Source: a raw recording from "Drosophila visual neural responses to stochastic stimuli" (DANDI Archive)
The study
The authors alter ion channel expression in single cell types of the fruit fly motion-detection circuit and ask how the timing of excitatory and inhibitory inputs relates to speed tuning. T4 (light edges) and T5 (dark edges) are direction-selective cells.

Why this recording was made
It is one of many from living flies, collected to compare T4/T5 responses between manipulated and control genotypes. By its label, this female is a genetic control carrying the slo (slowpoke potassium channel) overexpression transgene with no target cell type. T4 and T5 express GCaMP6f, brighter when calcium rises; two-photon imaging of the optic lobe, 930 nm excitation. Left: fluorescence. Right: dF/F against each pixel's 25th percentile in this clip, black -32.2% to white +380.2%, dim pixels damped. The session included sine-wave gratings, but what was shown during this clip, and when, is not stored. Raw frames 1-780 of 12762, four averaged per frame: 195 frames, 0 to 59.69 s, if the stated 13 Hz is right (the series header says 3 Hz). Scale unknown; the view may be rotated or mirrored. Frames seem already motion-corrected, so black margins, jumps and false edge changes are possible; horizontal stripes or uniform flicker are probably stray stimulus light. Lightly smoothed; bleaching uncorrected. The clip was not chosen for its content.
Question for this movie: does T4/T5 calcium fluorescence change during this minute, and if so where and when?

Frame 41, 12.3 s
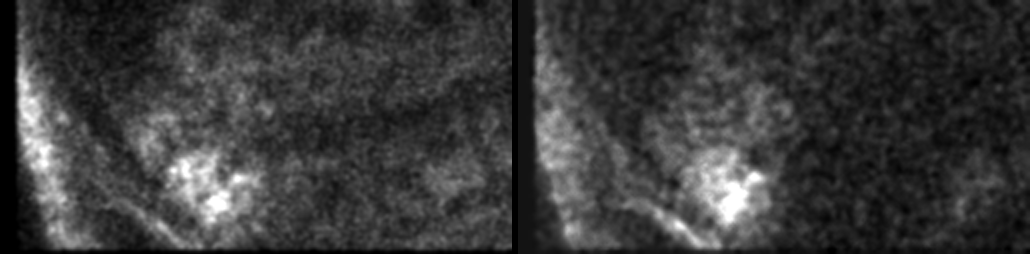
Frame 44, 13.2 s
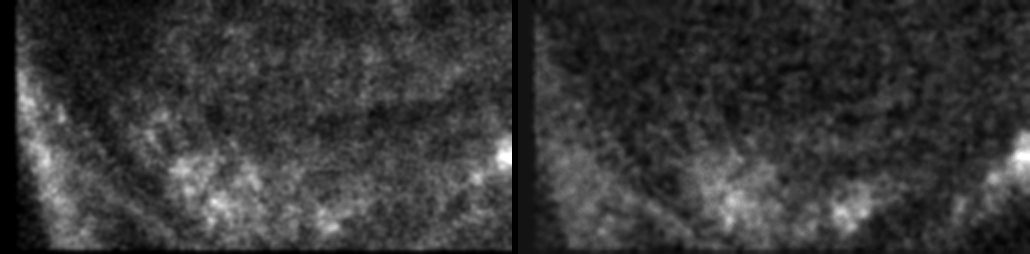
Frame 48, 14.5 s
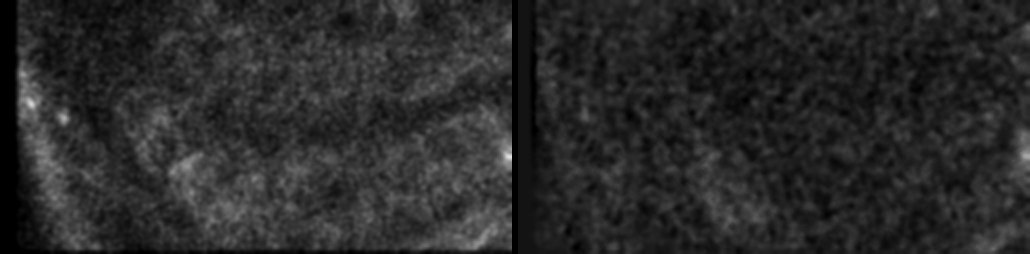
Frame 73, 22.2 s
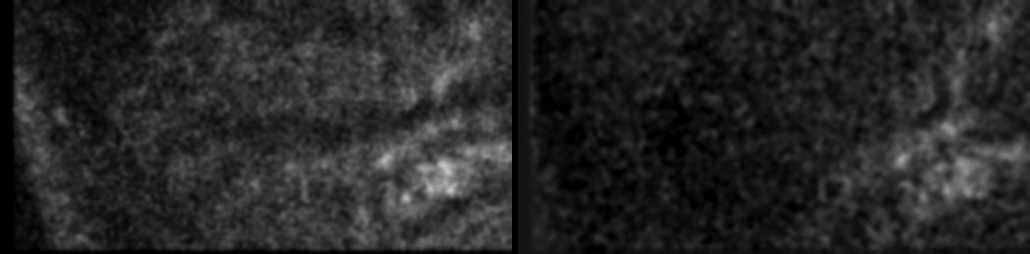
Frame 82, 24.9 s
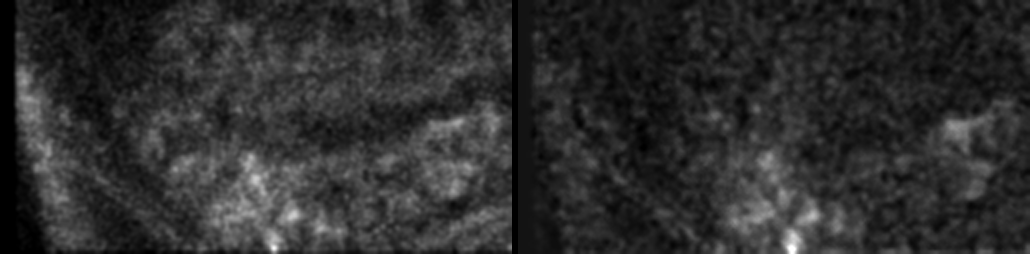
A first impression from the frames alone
Calcium fronts in opposite directions use different sides of the same band. Seen: the fronts leaving the side strip (about 12.3, 24.3 and 57.5 s) run along the lower margin of the lower band. The two approaching it (about 33.2 and 45.5 s) run along its lane-facing side. Known: T4/T5 axons with different preferred directions end in separate, adjacent lobula plate layers. Inference: the band may hold two adjacent layers with opposite preferences, so layer structure could be read from activity alone. The stimulus is unknown and there are only five fronts. The edges could also have crossed different elevations.

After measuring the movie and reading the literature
Opposite sweeps light adjacent sides of one band
In 4 of 5 flies that could be measured, calcium sweeping one way along a band of motion-detecting cells lit one side of the band and sweeps the other way lit the neighbouring side, which fits the known sorting of these cells into layers by preferred direction.

T4 and T5 axon terminals fill four lobula plate layers, each with one preferred direction. A horizontally moving pattern should send a calcium front along one layer, and the reverse motion a front along its neighbour. The first reader saw something like this in one clip. What cannot be tested must come first: the stimulus, its contrast and elevation, and the anatomy are not recorded, so preference and layer identity remain inference.

The pattern itself holds for four of the five fronts named. In the main fly, fronts moving away from the side strip lie at 0.53-0.83 of the band's width from the dark lane, and approaching fronts at 0.14-0.29. A motion measure over the whole minute changes sign near mid-band. The fifth front, at 57.5 s, starts mid-band and is set aside. The division is incomplete: near the strip both directions share pixels, and including that region shrinks the offset to 9-44 px.

Other animals give the stronger evidence. Sweeps are time-locked between flies: in 8 of 10 fly pairs no circular shift matched as well as the true alignment. Of five measurable flies, four divide the band the same way; all 16 pairings of leaving and approaching sweeps in them are positive. They comprise two slo controls, one cac RNAi control and one Mi1-slo fly, so nothing is claimed about genotype. The fifth, other6, gives mixed signs, and other2 cannot be judged.

Processing is an unlikely cause. Raw fluorescence, three thresholds and boxes common to all flies keep the sign, and main-fly shifts are at most 3 px, though shifts were not measured in the other flies. Averaging four raw frames blurs the sweep mostly along its path. The clip is 780 of 12762 raw frames, so long-term stability of the boundary is unknown. A placebo comparison had too few usable windows, and some of those also gave large offsets; the case rests on repeated sign, not on size.

The best explanation, about 85% likely, is two adjacent terminal layers with opposite horizontal preferences. Elevation, contrast or presentation order remain possible, since both sweeps in one direction precede both in the other.

It is not new. Direction-specific sublayers in T4/T5 calcium imaging are published (PMC5047565), and sorting pixels by layer is routine (PMC13211874). The source paper's full text could not be read; its abstract does not mention layers.

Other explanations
1) Elevation: leftward and rightward patterns at different heights. For: no stimulus log, and a fixed schedule could repeat it in every fly. Against: the boundary runs parallel to the band. Not tested. About 0.05.
2) ON versus OFF response (T4 against T5) or presentation order instead of direction. For: polarity unknown; both right sweeps come before both left ones. Against: T4 and T5 of one preference share a layer, and repeats of a direction use similar pixels though 40 frames apart. Not tested. About 0.06.
3) Artefact of motion, dF/F scaling, averaging or my choice of region. Against: raw fluorescence, three thresholds and common boxes give the same sign in 4 flies; main-fly shifts are at most 3 px. For: shifts were not measured in the other flies, and other5 has a frame with a black margin inside a sweep. About 0.02.
4) Spontaneous travelling waves. Against: sweeps are time-locked between flies. About 0.02.

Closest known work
Nearest: PMC5047565 (passages opened). Two-photon GCaMP5 in T4/T5 terminals; gratings in four cardinal directions activate specific sublayers of the lobula plate. Same: direction-to-layer map read from calcium. Differs: known gratings and responses averaged over the stimulus; here single sweeps with unknown stimulus.
PMC5582866 (passages opened): states layers 1 front-to-back, 2 back-to-front, 3 up, 4 down, citing Maisak et al. 2013 (original not opened).
PMC13211874 (passages opened): GCaMP6f in T4/T5, pixels assigned to lobula plate layers A-D as routine.
PMC6797552 (passages opened): chiasm anatomy, context only.
PMC6823504 (passages opened): searched for the stimulus; nothing relevant.
Left as new: nothing biological; only that the boundary is visible in one unlabelled minute.

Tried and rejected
- 57.5 s front as a third leaving front: starts mid-band, no clear counterpart in other flies.
- Whole-field correlation: in the main fly the leaving sweeps correlate 0.56 with each other but 0.48 and 0.42 with the first approaching sweep; within the band beyond the strip this becomes 0.57 against 0.07 and 0.13. That restriction was chosen after seeing the maps; common boxes were run as a check.
- Placebo windows away from the sweeps: uninformative. Only 2, 5, 0 and 14 usable pairs; 8 of those 21 reached 20 px, so ordinary activity can also differ in depth. The evidence is consistent sign across repeats and flies, not offset size alone.
- other6: same-direction overlap for leaving repeats only 0.07, mixed signs.
- other2: unusable.
- Polarity, elevation, speed and vertical directions could not be determined.

